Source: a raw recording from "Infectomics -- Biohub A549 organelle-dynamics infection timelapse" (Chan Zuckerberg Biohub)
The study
An archive of live A549 human lung adenocarcinoma cells carrying fluorescent organelle reporters, imaged in 3D over time on the Mantis label-free and light-sheet microscope, uninfected or with Zika or dengue virus. With this TOMM20 marker the record lists uninfected control and dengue fields, 12 each.

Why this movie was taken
It is one of several dengue fields (MOI 5), collected for comparison with uninfected fields; it was not chosen for what it shows. Top panel: light-sheet fluorescence, green = TOMM20 (mitochondria), a projection that may not span the cells' whole depth, gamma 0.7, brightest parts may saturate. A viral sensor (magenta) is listed, but this well shows only background there, so no channel reports which cells are infected. Bottom panel: label-free phase of the same field, one plane. 0.168 µm per pixel; 33 frames, 24.9 min apart, from 5 h to 18.3 h after infection (taking the archive's hours post perturbation as the first frame). Frame 15 is empty and shown black. Bleaching, drift and focus are not corrected. Fields of one well may overlap.

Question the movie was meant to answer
Do the mitochondria and the cells' appearance change over these hours after dengue virus is added, and if so how, when and in which cells?

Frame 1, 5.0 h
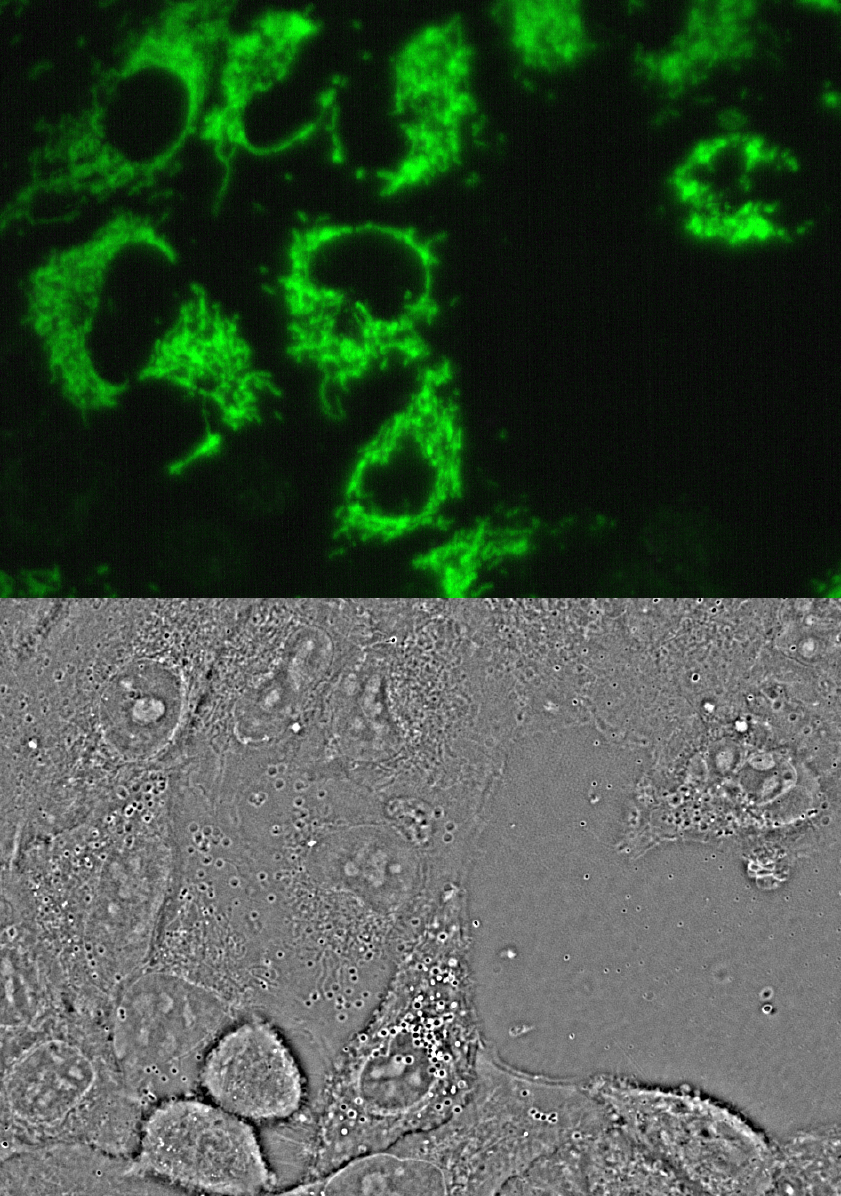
These A549 lung epithelial cells carry a reporter on TOMM20, a receptor of the outer-membrane complex that imports nuclear-encoded proteins, so the signal traces mitochondrial shape and position. Mitochondria normally fuse, divide and travel along microtubules, balancing network form against energy demand. Dengue virus enters by endocytosis and replicates on ER membranes, which contact mitochondria. In other studies it has been reported both to elongate mitochondria by restraining DRP1-driven fission and to fragment them by cleaving mitofusins, and to draw on lipid droplets; the movie can test for such changes, but not tell which cells are infected.

At 5 h, probably before much viral protein has accumulated, most labelled cells keep dense networks of short and long tubules around or to one side of a dark nucleus, with a few thin strands reaching outward. The cell at the edge of the open space to the right has coarser, clumped mitochondria, so the population is already uneven. Phase shows flat, attached cells with clear nucleoli. The spindle-shaped cell bordering the gap is packed with refractile granules, possibly lipid droplets or vesicles. Two thick, rounded cells and several flat neighbours show almost no TOMM20, probably from low reporter expression rather than lost mitochondria.

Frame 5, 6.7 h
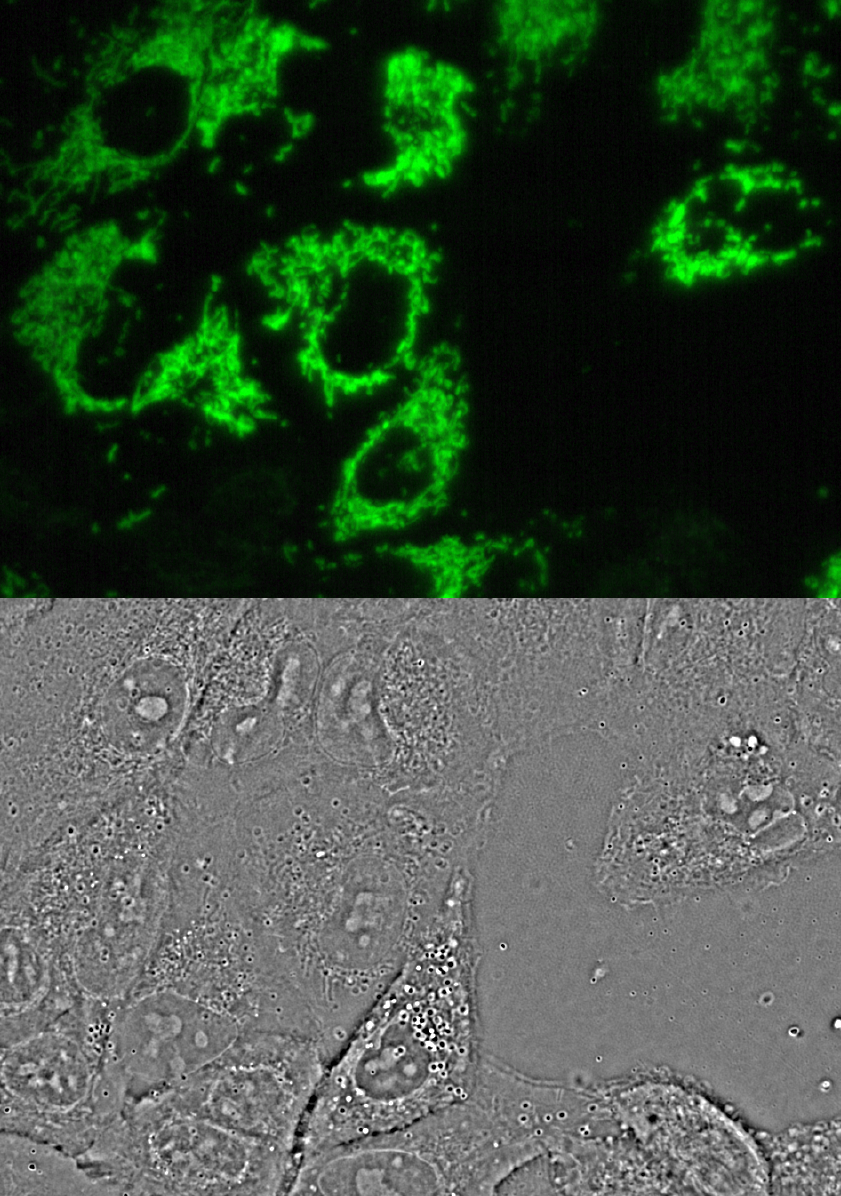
The cells are remodelling and moving normally, with no population-wide mitochondrial change yet. The two thick, rounded, TOMM20-poor cells had largely flattened by 5.4 h and now show nuclei with nucleoli. As an adjacent, similarly sized pair that respread together, they are probably daughters of a recent division rather than dying cells, though the division itself was not seen. The cell beside the gap has pushed a broad, thin lamella into the open space, and its clumped mitochondria now form a more continuous band around the nucleus.

In the central cell, mitochondria that lay mainly on one side of the nucleus have spread around it and to its flank as the nucleus changed orientation, probably through motor transport and cytoskeletal rearrangement. Several long outlying strands have given way to short, separate pieces, consistent with local fission or retraction, although slight focus change could hide links. The main networks remain tubular, so this is not general fragmentation. The spindle-shaped cell keeps its granules.

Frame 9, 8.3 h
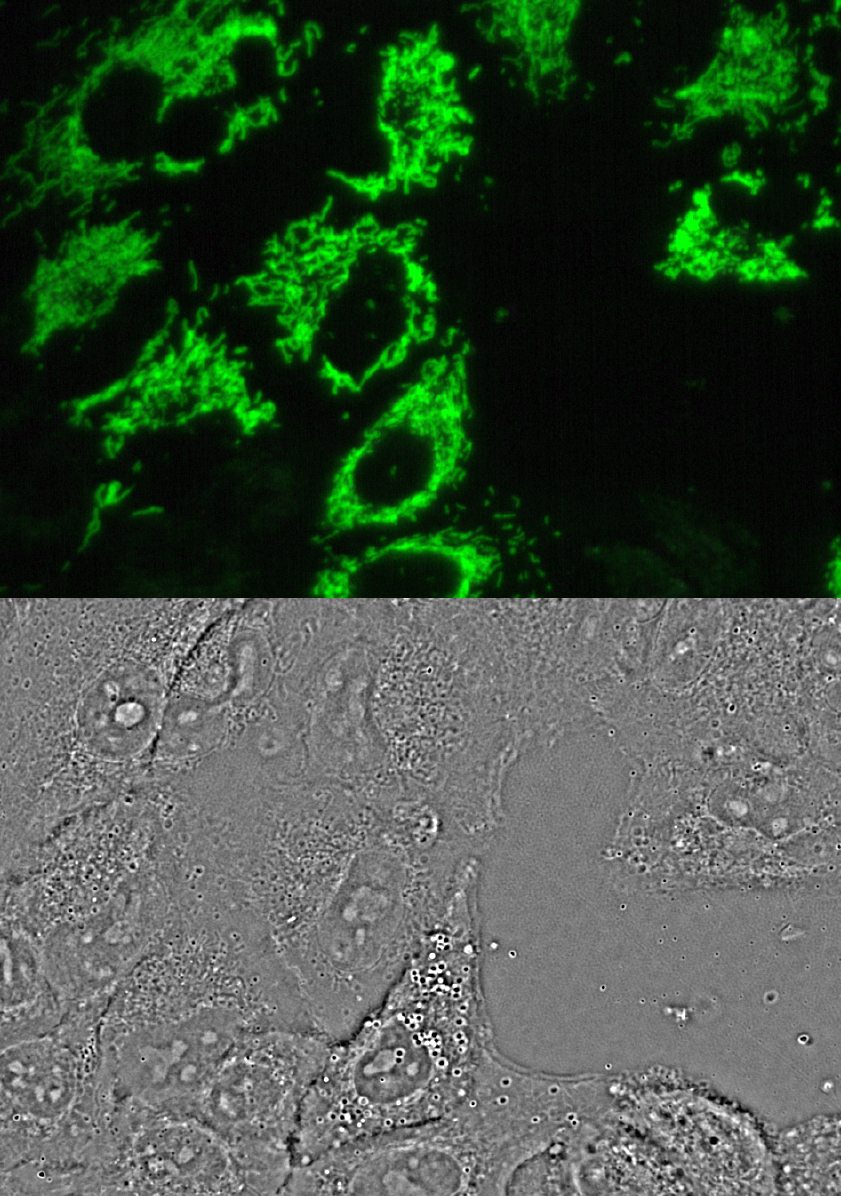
The cells are relocating their mitochondria around moving nuclei while keeping them tubular, with no shared shift toward fragmentation or hyperfusion. In the central cell, mitochondria have gathered again on one flank of the nucleus, leaving a thin, broken band on the other; the earlier spreading was therefore reversible. The tubules resolve more clearly now, but focus changed during this interval, so that alone is not evidence of elongation.

In the left-hand pair, the paler cell loses the mitochondrial arc around its nucleus and packs its network to one side. From beside its triangular neighbour, a thin mitochondrial strand reached outward by about 7.1 h, then separated, leaving an isolated cluster, probably through motor transport plus fission or pulling. The gap-edge cell's ring has opened, with mitochondria massed between nucleus and free margin, perhaps following cytoskeletal reorganisation.

The spindle-shaped cell retains both its granules and a dense tubular network, so its granules are not accompanied by mitochondrial fragmentation. None of this singles out infected cells.

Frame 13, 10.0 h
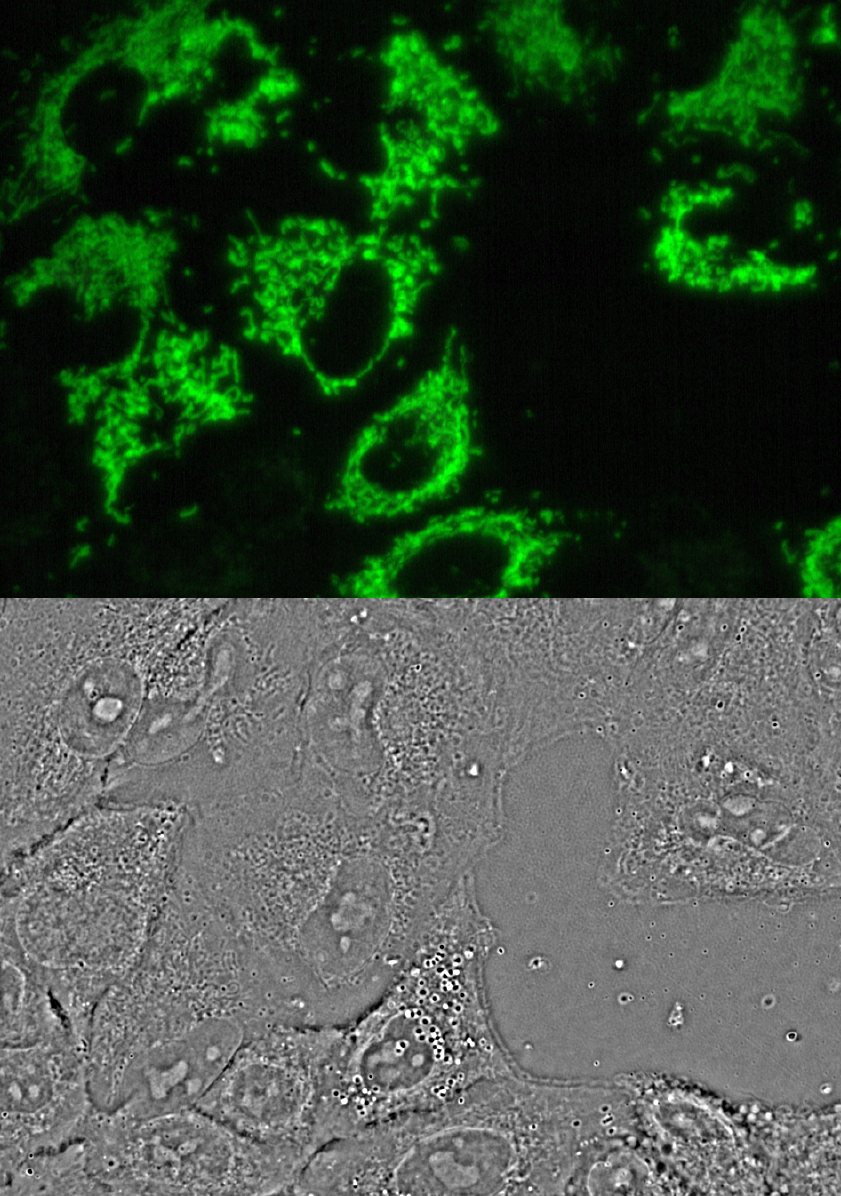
The cells' mitochondria are beginning to differ from one another. In the central cell, the long tubules seen at 8.3 h have largely given way to short rods and dots beside the nucleus, although a thin strand still curves around one nuclear end. Increased fission or reduced fusion would explain this; softer focus between 8.7 and 9.6 h hides when it began and may exaggerate it. The triangular neighbour also has shorter pieces, while the granule-filled spindle cell remains tubular, so granules and shortening do not go together.

The triangular cell's network sent an arm along its nucleus by about 8.7 h, reaching the position of the isolated cluster, which probably rejoined it. This favours transport over permanent loss.

The paler cell of the left-hand pair has drawn in to a sharp outline by 10.0 h, and its large, grainy nucleus no longer shows clear nucleoli. It may be entering mitosis, though a focal difference could also hide nucleoli. Dengue cannot be assigned as the cause of either change.

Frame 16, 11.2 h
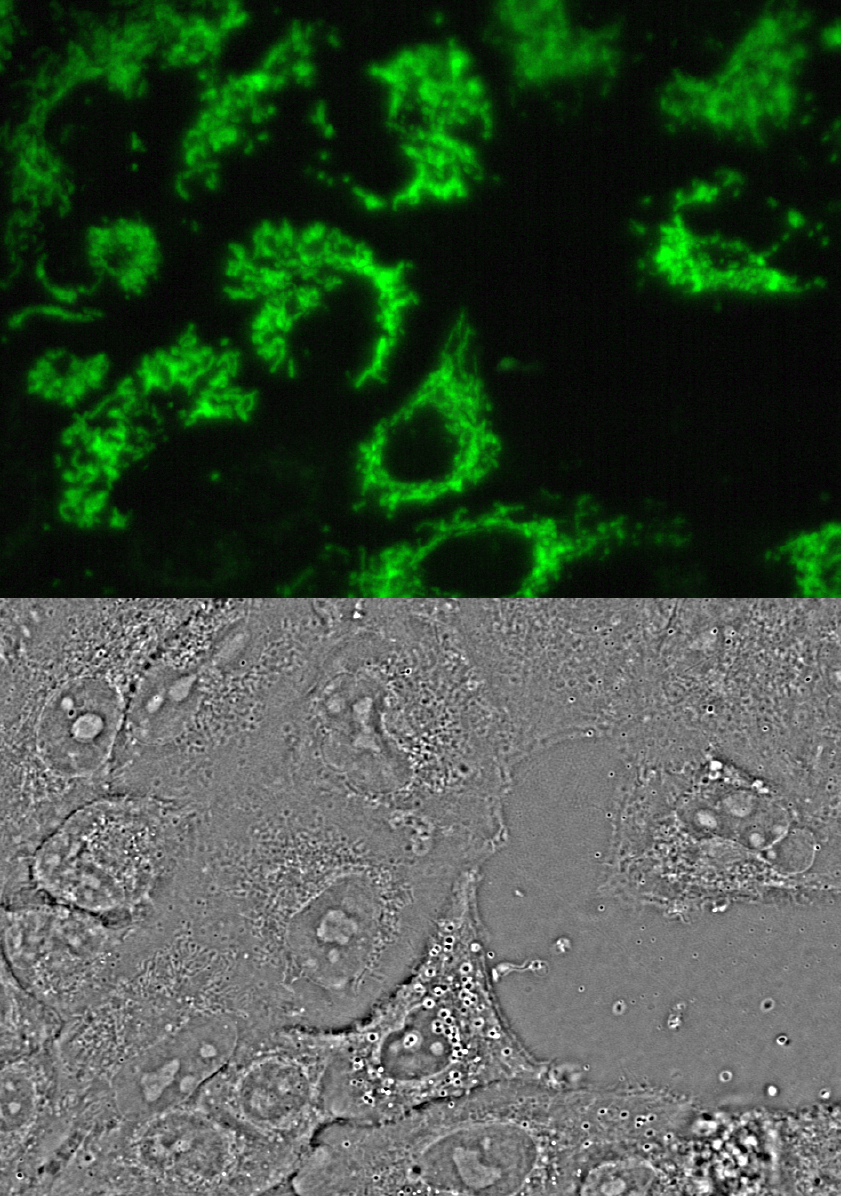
The paler cell of the left-hand pair has divided, supporting the suspected mitotic entry. By 10.4 h it had rounded up, with short mitochondria scattered through it; by 11.2 h two smaller cells occupied its place, each with its own compact mitochondrial group. In other cells, mitotic CDK1 activates DRP1, fragmenting the network so that it can be shared between daughters. That probably explains the short pieces here, so this cell's fragmentation need not be viral. Cytokinesis itself was not seen.

The central cell has lost the mitochondrial strand around one end of its nucleus. It was broken by 10.4 h, and the network is now an open horseshoe of clumped, mostly short tubules, though blur may merge neighbours. The spindle cell keeps both granules and long tubules.

Beside the gap, a TOMM20-poor cell has become intensely granular in phase and its nucleus is no longer visible, suggesting rounding or blebbing, perhaps early death or mitosis; its infection status is unknown.

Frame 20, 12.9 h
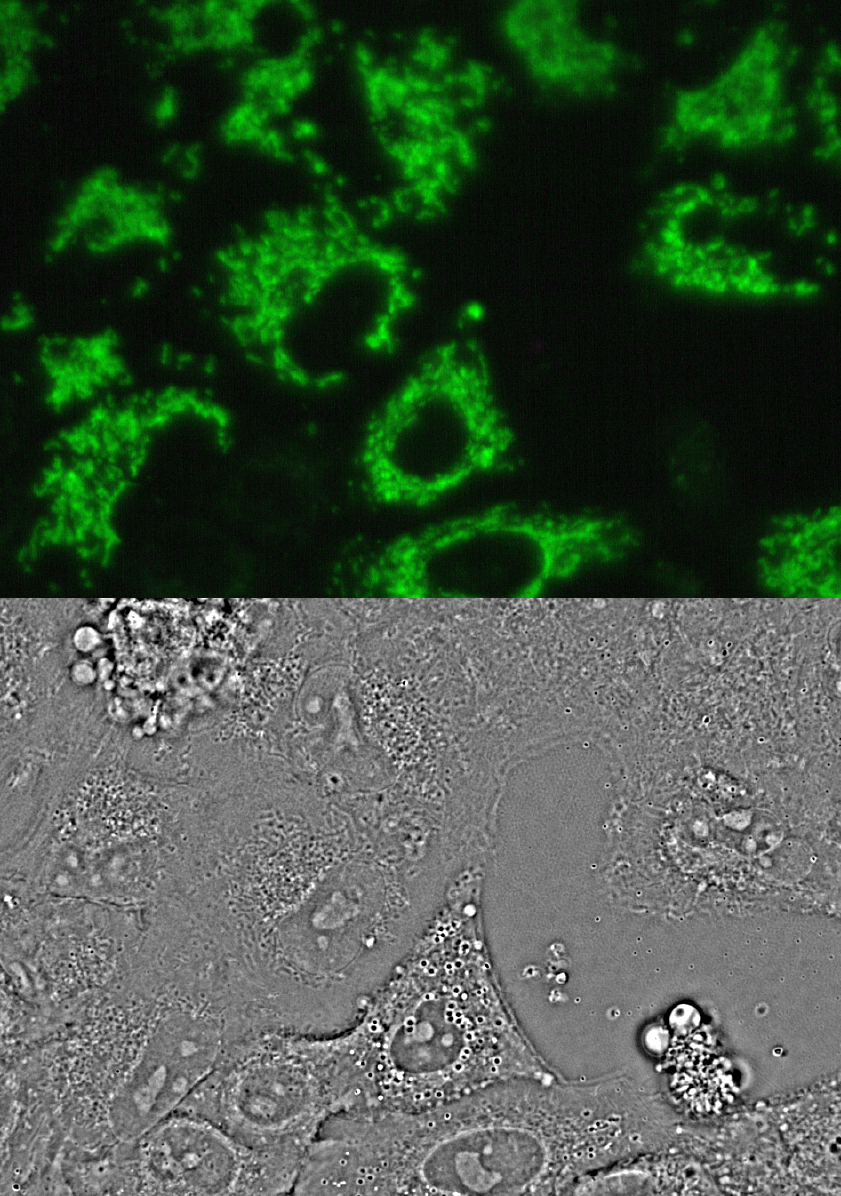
Two cells are now collapsing. At 12.5 h the large upper-left cell still has a round nucleus with a prominent nucleolus, wrapped in a broad mitochondrial network. By 12.9 h a blebbing mass fills its place, that nucleus is no longer visible and its TOMM20 signal has fallen to background, while adjoining cells keep theirs. The resident itself has therefore most likely collapsed within 25 min. Death would explain this, though mitochondria lifted out of the imaged depth would also lose signal.

The TOMM20-poor cell beside the gap had pulled in by 12.1 h into a compact, granular body with large, smooth blebs, and it has not respread, which favours apoptosis-like contraction over mitosis. No death marker is present and infection cannot be assigned in either cell.

The recent daughters are instead respreading, and nucleoli have reappeared in at least the upper one, whose mitochondria form a cap beside its nucleus.

In the central cell, strands nearly encircled the nucleus at 11.7 h, reopened, then partly extended again, so losing the strand was reversible. The spindle cell has withdrawn most of its long apical tubules, leaving a dense perinuclear ring, while refractile granules extend to its tip. Transport or local fission could do this; softer focus makes pieces within the ring too unclear to call it fragmented.

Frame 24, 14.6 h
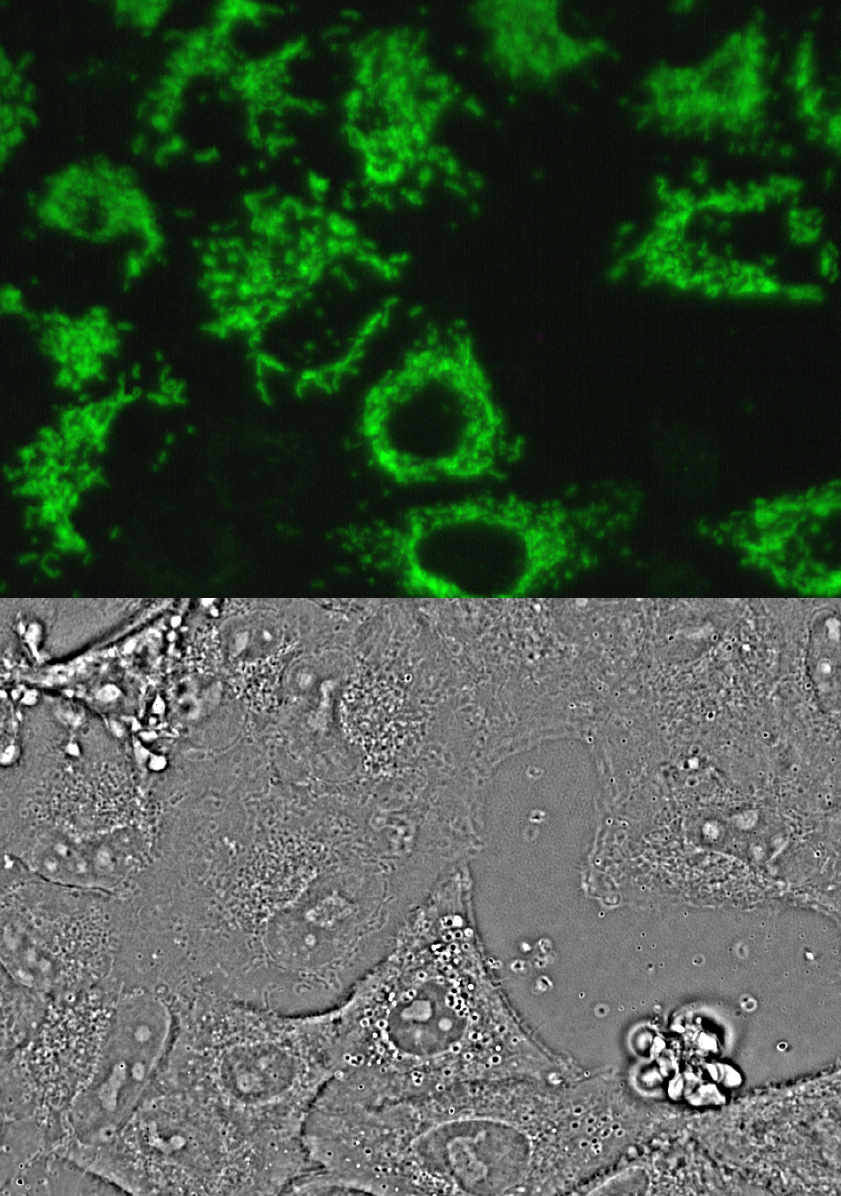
The central cell keeps rearranging its mitochondria without collapsing its network. Its dense flank loosens into separate short rods, while the strand across the far side of the nucleus breaks by 14.1 h and is a longer, branched filament again by 14.6 h, probably through transport and local fusion or realignment. Sharper focus helps resolve individual rods, so this is not clear evidence of new fragmentation.

The triangular cell, now at the lower left, breaks up its mitochondrial arc over the nucleus from 13.3 h, leaving a few isolated pieces. The spindle cell draws its mitochondria into a more even perinuclear ring in which short tubules are resolved again, with its granules still present. The upper daughter extends a mitochondrial tail from its cap, consistent with continued respreading.

The dying cell beside the gap turns into a cluster of large, smooth blebs. The collapsed upper-left cell sheds or withdraws many blebs and is drawn out into pointed arms by 14.6 h. Its nucleus and mitochondrial network have not reappeared beneath or beside it; the tubules around the mass belong to neighbours. That fits the resident having collapsed rather than a cell resting on top of it. No change is shared widely enough to implicate dengue.

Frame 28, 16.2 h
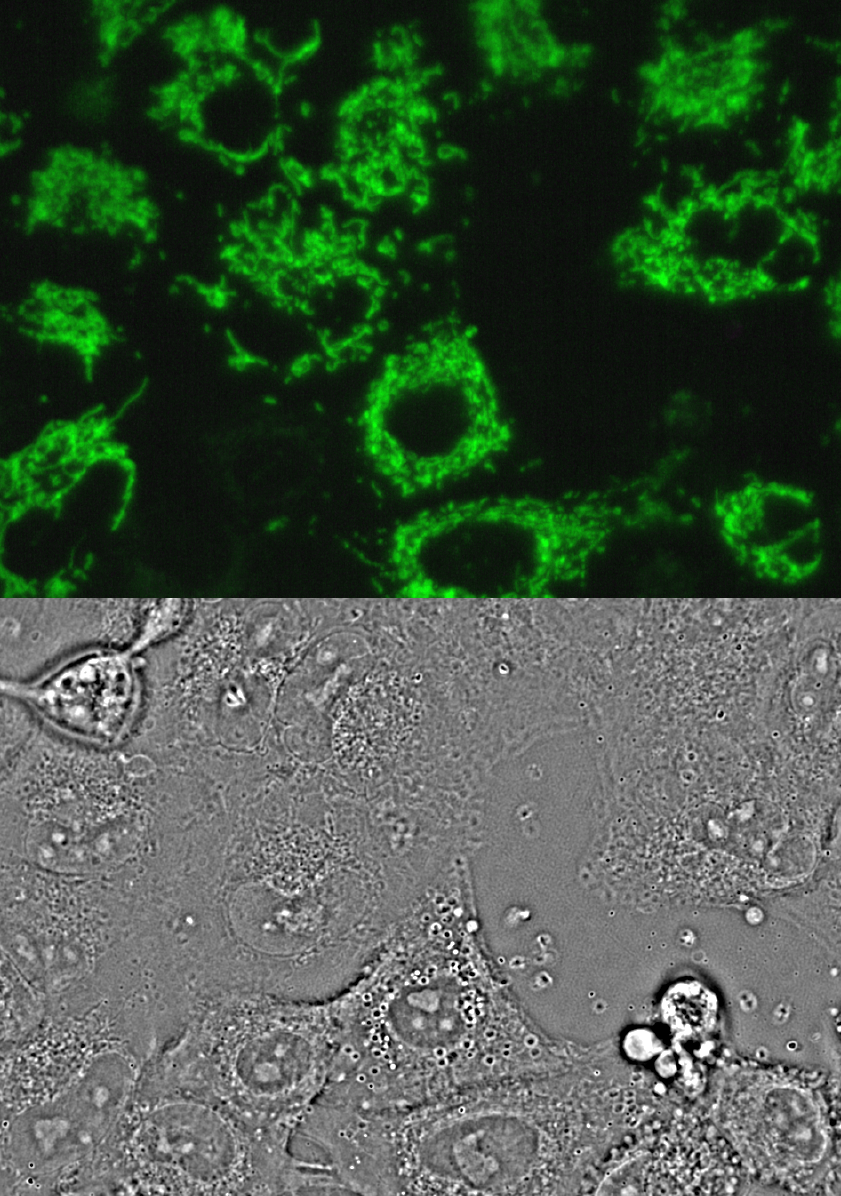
The triangular cell at the lower left, whose pieces were shorter at 10.0 h, now lengthens its mitochondria, so shortening can be reversed within one cell. It gathers its network beside the nucleus by 15.4 h, then by 16.2 h sends out long tubules, one hooking around the nucleus, probably by microtubule transport plus fusion; sharper focus may add to the apparent length. The central cell loses and regains its far-side strand again, its dense flank still a mixture of rods and short tubules. The spindle cell keeps its ring and granules.

The lower-right cell thickens by 15.0 h and is a small, rounded body, about 15 µm across, with clumped mitochondria at 15.4 h; by 16.2 h it has flattened, with nucleoli in a clear nucleus and a mitochondrial cage around it. Division partly out of view would explain the small size and quick respreading, although transient retraction is possible.

The dying cell beside the gap resolves into a few separate spheres, consistent with apoptotic fragmentation. The collapsed upper-left cell loses its blebs by 15.0 h and becomes a smooth, vacuole-filled body held by thin processes. It carries only a dim, diffuse TOMM20 glow where tubules once were, so it has probably stopped blebbing as a shrunken, dying cell rather than recovered.

